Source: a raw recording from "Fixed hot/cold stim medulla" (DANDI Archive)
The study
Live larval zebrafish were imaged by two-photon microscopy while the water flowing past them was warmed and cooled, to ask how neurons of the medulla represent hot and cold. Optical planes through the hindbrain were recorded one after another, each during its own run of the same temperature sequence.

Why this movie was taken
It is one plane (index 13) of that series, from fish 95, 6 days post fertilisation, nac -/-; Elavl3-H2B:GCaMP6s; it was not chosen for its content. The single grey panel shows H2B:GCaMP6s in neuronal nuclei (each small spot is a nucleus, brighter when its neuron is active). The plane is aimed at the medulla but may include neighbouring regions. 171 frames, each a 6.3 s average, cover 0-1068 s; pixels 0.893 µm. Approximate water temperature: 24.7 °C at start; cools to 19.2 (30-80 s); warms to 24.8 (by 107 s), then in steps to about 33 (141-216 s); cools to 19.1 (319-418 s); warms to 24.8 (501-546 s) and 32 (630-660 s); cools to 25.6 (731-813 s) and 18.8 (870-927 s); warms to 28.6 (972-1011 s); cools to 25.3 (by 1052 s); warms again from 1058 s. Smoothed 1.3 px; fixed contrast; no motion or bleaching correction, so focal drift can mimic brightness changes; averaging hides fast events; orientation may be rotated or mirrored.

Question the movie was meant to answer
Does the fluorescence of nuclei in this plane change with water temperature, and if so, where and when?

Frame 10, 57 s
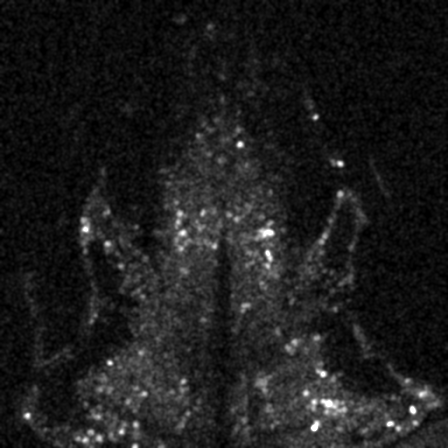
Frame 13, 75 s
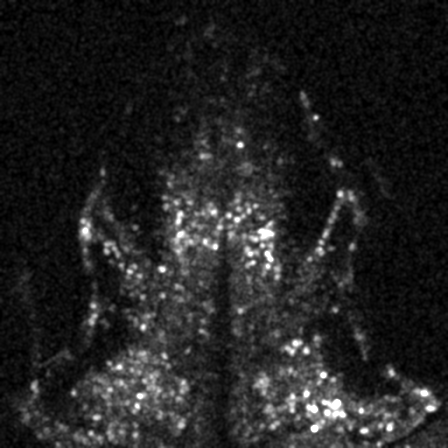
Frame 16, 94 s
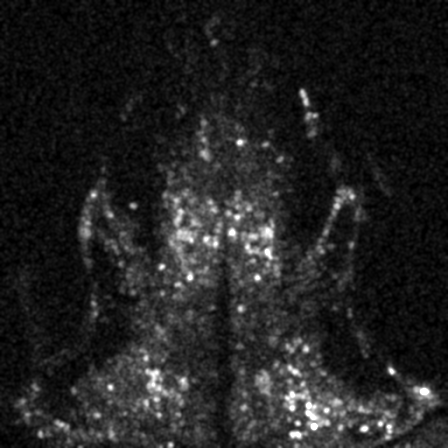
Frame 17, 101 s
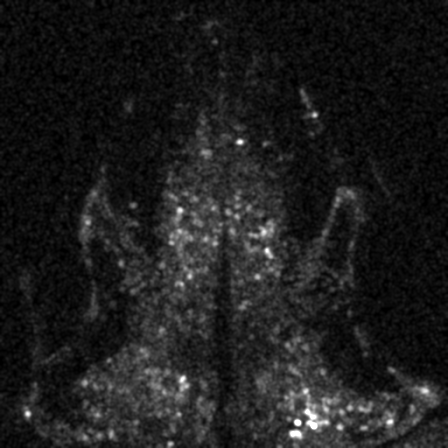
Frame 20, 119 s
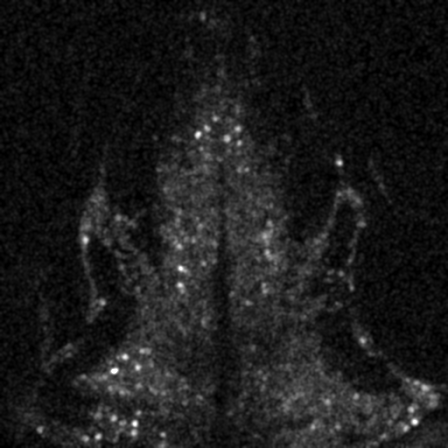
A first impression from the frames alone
Deep cold triggers the population event, which then ends by itself. Seen: the medial cluster rises from about 57 s, 390 s and 892-911 s, each time below about 22-23 °C. It falls at about 101 s, 430-452 s and 949-955 s, so each event lasts about 40-60 s. In the first trial the water was rewarming when the event ended, while in the other two it was still held cold. Inference: crossing a cold threshold may launch a network or arousal state of roughly fixed length, rather than a continuous readout of temperature. Adaptation, or rate coding gated by cold, would also fit. Rewarming and a depth shift coincide with the end of the first event, so only two trials separate the duration from the stimulus.

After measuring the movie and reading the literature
Hindbrain cold bursts follow cooling, not a clock
When the water cools towards 19 °C many hindbrain neurons light up and most fade within about a minute of the cooling stopping, while a minority stay lit until rewarming, which looks like ordinary adapting cold sensing and not a burst of fixed length.

Limits first: pulse length and cooling rate were not varied independently, there is no tail record or activity-independent marker, and no model predicts fish 90.

The first reader saw a burst of nuclear calcium at each deep cooling and proposed that crossing a cold threshold launches a network state of roughly fixed length. The bursts are real: 3 of 3 coolings, 276 of 513 detected spots, with flat background. In both cold holds the mean does fade while the water is coldest.

Fixed length is not supported. Widths at half height are 28, 59 and 42 s, and peaks come 2, 3 and 9 s after cooling ends. Across six movies from three fish, 17 of 18 peaks lie within -1 to +11 s of ramp end. Some regularity is built in, since 22.5 °C is always crossed 26-38 s before cooling stops. Recruitment in the long ramp is staggered, from 27.6 to 20.4 °C, unlike a sharp threshold.

Nor does the event fully end by itself. At the end of the long hold cold cells average 1.08 dF/F, falling to 0.17 after rewarming; the residual collapses in 6 of 6 movies. In fish 90, 61 and 80% of the mean outlasts the holds.

Simple adaptation, cold relative to the recent past, predicts left-out trials better than a fixed pulse in 6 of 6 movies. If rewarming may abort the pulse, the main movie is almost a tie (0.61 v 0.63); on the two holds alone adaptation wins clearly (0.58 v -0.36, better in 6 of 6). My earlier model, cooling rate times coldness, did worse than adaptation everywhere and is dropped.

Single spots differ. Of 188 strong cold spots, 123 fade and 34 persist, and persistence carries over to the next hold in 6 of 6 movies (rho 0.30-0.57). Two classes or a continuum is untested.

Focus drift is present: a static streak outside the brain varies by 14%. It moves in opposite directions in the two holds while cells fade in both, so it is not the main cause, but it may sharpen falls on rewarming.

Adapting cold sensing is therefore the best description (about 80%); its site is unknown. It is not new in kind. Zebrafish cells tuned to colder absolute temperature and to falling temperature are known (PMC10310322). Cooling to 11 °C produces a calcium surge that stays up until rewarming (PMC8996001), which may overlap with the sustained part. No paper for this dataset was found.

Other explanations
1. Fixed-length network or arousal event, able to be cut short by rewarming: about 8%. For: nearly ties on all three main-movie events (0.61 v 0.63) and beats rate-times-coldness in 3 of 6 movies. Crossing-to-half-decay in trials 2 and 3 is fairly close in the main movie (58 and 66 s). Against: worse than adaptation in 6 of 6 on all events and in 6 of 6 on the two holds alone, where it has no predictive value (-0.05 to -0.96); recruitment is staggered; a residual lasts to rewarming. Design limit: 22.5 °C crossing to ramp end is 26-38 s in every trial, so protocol alone gives similar lengths. The decisive test, varying pulse length and cooling rate, cannot be run here.
2. Cold-level readout without adaptation: under 5% for the main fish (fit R2 0.40 v 0.72 for rate-times-level); it is the least bad model for fish 90.
3. Focus shift: about 5% as main cause. The static streak rises late in hold 2 (0.043 to 0.051) and falls in hold 3 (0.049 to 0.044), opposite signs, while the cells fade in both. It may sharpen the falls near 100 and 1000 s.
4. Cold-induced calcium surge or weak calcium extrusion: 5-10% as a contributor. Against: onset is at 20-27 °C and the mean fades while coldest. Not separable from the sustained part without other markers.
5. Swimming or struggle: no tail record. In fish 89 an event at steady 25.3 °C recruited 27% of cold cells.

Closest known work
Nearest: PMC10310322 (passages opened). Larval zebrafish two-photon imaging with random heat stimuli; reports classes excited by colder absolute temperature (cluster 12, mainly hind- and midbrain) and by falling temperature (cluster 4, forebrain-enriched). Same: level-like and change-like cold coding in this animal with nuclear GCaMP6s. Differs: laser heat, not cooling to 18 °C with holds. Left as new: only the response to a long cold hold in these planes.
PMC8996001 (passages opened): cooling larvae to 11 °C raises calcium widely in pretectum and hindbrain, earlier in hindbrain, with variable onset between neurons; stays high until rewarming. Same: hindbrain calcium rise on cooling. Differs: deeper cold, sustained, read as potentially harmful.
PMC10624821 (passages opened): fly thermosensory neurons, transient ON cells tracking rate of change beside non-adapting 'thermometer' cells. Same: phasic and tonic pair. Differs: insect; those ON cells ignore absolute temperature and direction.
PMC5214752 (passages opened): mouse spinal projection neurons selective for cold; the passages say nothing on adaptation to a hold.
PMC8456632 (not opened; abstract only): temperature changes larval swimming statistics.

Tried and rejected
Plain fixed-duration pulse, pure level and pure rate models: rejected as general accounts, with fish 90 unexplained. Fixed pulse with abort on rewarming: weakened, not excluded. My own rate-times-coldness account: beaten by simple adaptation in 6 of 6 and dropped. Adding a level term: no useful gain in the main movie. Threshold-crossing to half-decay, as the first reader suggested: 44-48 s in trial 1, 58-125 s in trial 2, 66-96 s in trial 3. Pattern correlation as a plane test: inconclusive since activity changes the pattern. The phasic/sustained sort is circular for hold 2; only carry-over to hold 3 counts. Excerpting and averaging: whole recordings were used, single planes without projection. The 6.3 s averages and slow nuclear indicator blur timings by several seconds and may lengthen decays, but cannot make 28 v 59 s or a residual that lasts about 80 s. Saturated pixels are 0.05%, so a few peaks are clipped.

